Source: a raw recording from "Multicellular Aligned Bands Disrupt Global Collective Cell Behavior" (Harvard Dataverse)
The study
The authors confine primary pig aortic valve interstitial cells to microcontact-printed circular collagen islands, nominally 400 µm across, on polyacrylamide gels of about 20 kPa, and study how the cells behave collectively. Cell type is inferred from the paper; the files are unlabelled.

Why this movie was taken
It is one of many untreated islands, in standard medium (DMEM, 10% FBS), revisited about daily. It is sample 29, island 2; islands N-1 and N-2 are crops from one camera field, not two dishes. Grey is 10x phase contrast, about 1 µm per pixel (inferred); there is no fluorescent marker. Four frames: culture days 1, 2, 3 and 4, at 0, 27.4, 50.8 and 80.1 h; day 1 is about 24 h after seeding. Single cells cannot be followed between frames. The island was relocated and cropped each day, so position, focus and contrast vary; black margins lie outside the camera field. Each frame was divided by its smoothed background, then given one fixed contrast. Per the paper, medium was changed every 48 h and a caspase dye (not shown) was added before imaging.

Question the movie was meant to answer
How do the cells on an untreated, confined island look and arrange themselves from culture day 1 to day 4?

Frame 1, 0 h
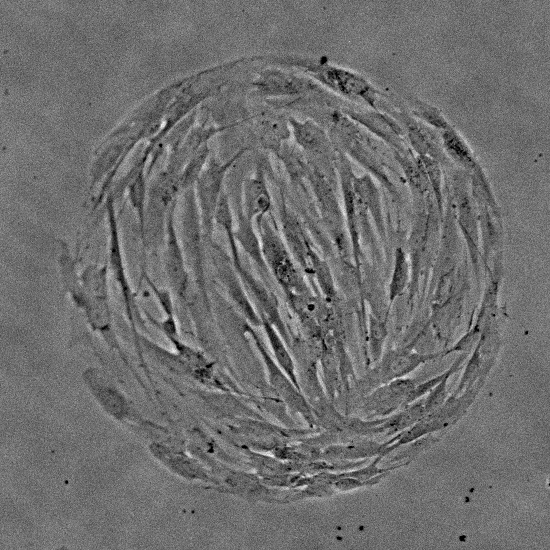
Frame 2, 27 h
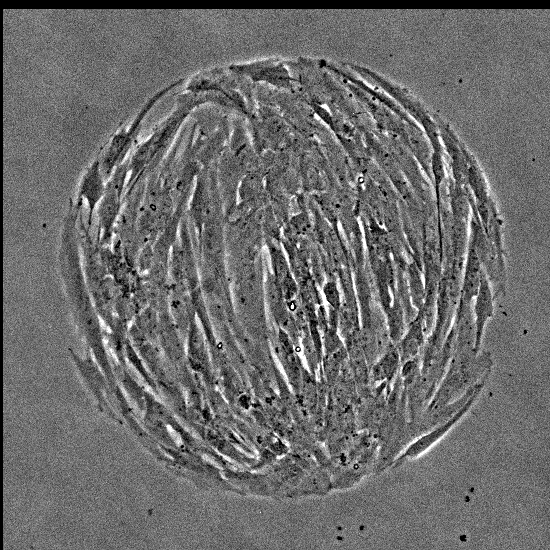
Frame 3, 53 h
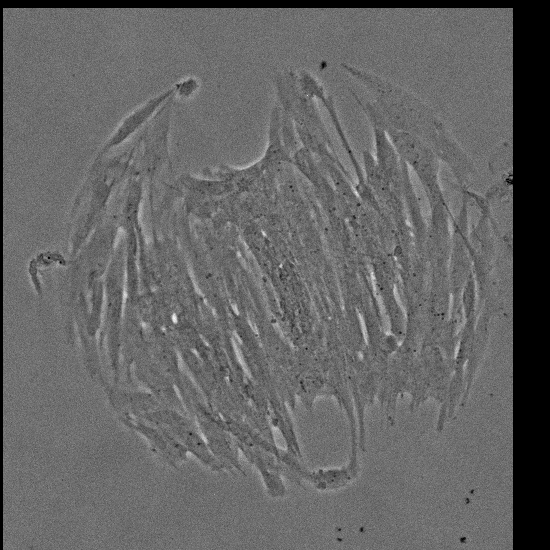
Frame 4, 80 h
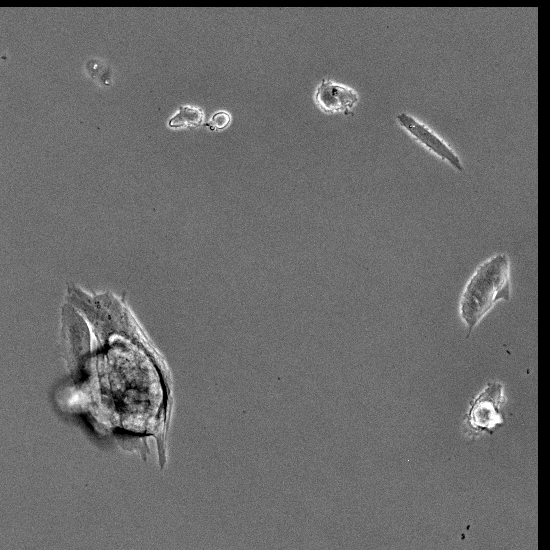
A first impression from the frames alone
The sheet partly tears behind its rim cells, leaving border-parallel cells separated from the interior. Seen: the lower hole is closed on its outer side by a strand lying near the former border. At the upper left a long tapered cell follows the border, with open space between it and the interior sheet. At the upper right a faint, flat border layer persists outside lens-shaped slits. Inference: in these places the weak plane is the junction between circumferential rim cells and axial interior cells, not only the adhesion to the outermost collagen. That would make the island a rim ring coupled to an axial core, and would also explain why scattered cells are left on the former rim on day 4. Parts of the upper pole are bare right to the border, so this is not the only failure mode.

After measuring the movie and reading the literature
Cell sheet tears at its aligned band's ends
In the three of four valve-cell islands that had opened by day 3, the gaps lay mostly near the ends of the aligned cell band, and cells remained along the edge outside only some of them, so a general peeling of rim from core is not shown.

What could not be tested comes first: no image exists between days 2 and 3, and there are no adhesion, junction or traction data, so where a gap begins is unknown.

On days 1 and 2 the valve cells fill a round island, with an aligned band running roughly top to bottom (77 deg) and cells following the border. By day 3 the sheet has partly come away. The first reader proposed that it fails at the junction between rim and core.

Debris registers days 1-3 to about a pixel. The lower hole is truly bare and closed by a strand just inside the old border. At the upper left, thin sheet fills the space behind the body of the border cell, but bare space does lie inside its tip. At the upper right the faint border layer is real; three of five slits clearly follow the band rather than the border, two cannot tell, and none was shown to be bare. Of six torn sectors, two have cells on the outer ring, two are mixed and two are bare to the border. Cells left outside a gap are thus real but not the rule; in island 16 none of four torn sectors has a covered outer ring, in 25-1 one does.

What the openings share is the band. In three of three islands open on day 3, bare border area lies on average 13, 21 and 14 deg from the band's ends, against 45 by chance. Each alone is only suggestive (10%, 4% and 7% of arbitrary axes do as well). The fourth island, 17-1, had not truly opened, and its small notches are partly off the poles.

In two lower-pole sectors here, the outer ring had lost its border-parallel order by day 2 (+0.69, +0.59 to -0.07, -0.17), before any hole. This is not general: the other four torn sectors were still positive, 25-1 tore where its rim looked border-parallel, and one pole of 16 became more border-parallel before opening. Rim-interior mismatch did not reliably predict opening either.

My reading is retraction along the band from its ends, leaving some adherent cells or tethers. The position is seen; tension and retraction are inferred, for three islands only. Rim-core separation remains possible locally: on day 4, 25-1 shows a border-parallel group parted from the contracted core.

Aligned fibroblast sheets are known to detach from edges, shrink most along their alignment and snag at pinned points (PMC13274700). Only the position at a self-formed band's ends would be new, and the unread source paper, whose title concerns these bands, may report it.

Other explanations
A. Rim-core delamination (first reader), about 0.2 as main mode; possible locally. For: closed lower hole; 2 of 6 torn sectors here and 1 in 25-1 have a covered outer ring, 2 more here are mixed; on day 4 in 25-1 a border-parallel group is separated by a lens gap from the contracted core. Against: 2 of 6 sectors here, and all 4 in 16, have mostly bare outer rings (0.64-0.96); rim-interior mismatch on day 2 correlates only weakly or not at all with opening (rho 0.32, 0.41, 0.04); slits A-C follow the band. On flanks rim and axial cells are parallel, so the junction is undefined.

B. Local loss of adhesion or poor collagen print, unrelated to alignment, about 0.12. For: edge loss reaches the border; collagen not imaged; 17-1's off-pole notches. Against: pole bias in three islands.

C. Cell death or handling, about 0.08. For: dark or rounded blobs near openings; medium change and dye addition. Against: pole bias. Dye channel not available.

D. The lower strand is a tether drawn out by retracting axial cells rather than a rim-cell remnant: about even. For: two legs continuous with axial cells; outer ring there not border-parallel on day 2. Against: wide body near the border, where flat cells lay on day 2.

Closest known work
PMC13274700 (opened), nearest: 3T3 fibroblast sheets on PDMS detach from edges, contract more along the alignment than across it, and stall at pinned points. Same: aligned contractile sheet, edge start, retraction along alignment, adherent points. Different: patterned PDMS, mostly released by scalpel, millimetre scale, no circular island and no rim layer in the passages read. Left as new: only the position of openings at the ends of a self-formed band on a small disc, in 3 islands.
PMC8478414 (opened): fibroblasts on discs; 3T3 rim stays circumferential, REF 2c rim becomes radial by 48 h. Same: circumferential rim and its loss. Different: radial all round, no tear in the passages read.
PMC13469578 (opened): model of spontaneous holes linked to nematic defects. Different: simulated monolayer, no printed border in the passages read.
PMC5988777: abstract opening only, not opened.

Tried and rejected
My earlier statement that 86% of bare area has no strand outside it is withdrawn: connection to the outside does not exclude a border cell lying radially outside part of a bay. A first segmentation failed on bright gaps and the black margin; a fine-scale texture mask replaced it and visibly recovers the bay and lower hole. Bare values at 127-172 deg in 25-1 reflect its non-circular outline. Rim-interior mismatch was tested and did not reliably predict opening. Day-4 remnants were listed but not used: registration uncertain, few objects. Source lookups gave nothing.
Processing: background division and one fixed contrast cannot make holes with background-level texture, but phase halos and the mask's blur and erosion shift edges by several pixels and can make a thin outer ring look covered; narrow slits may be halo. No projection or averaging. Frames a day apart hide all the intermediate steps.

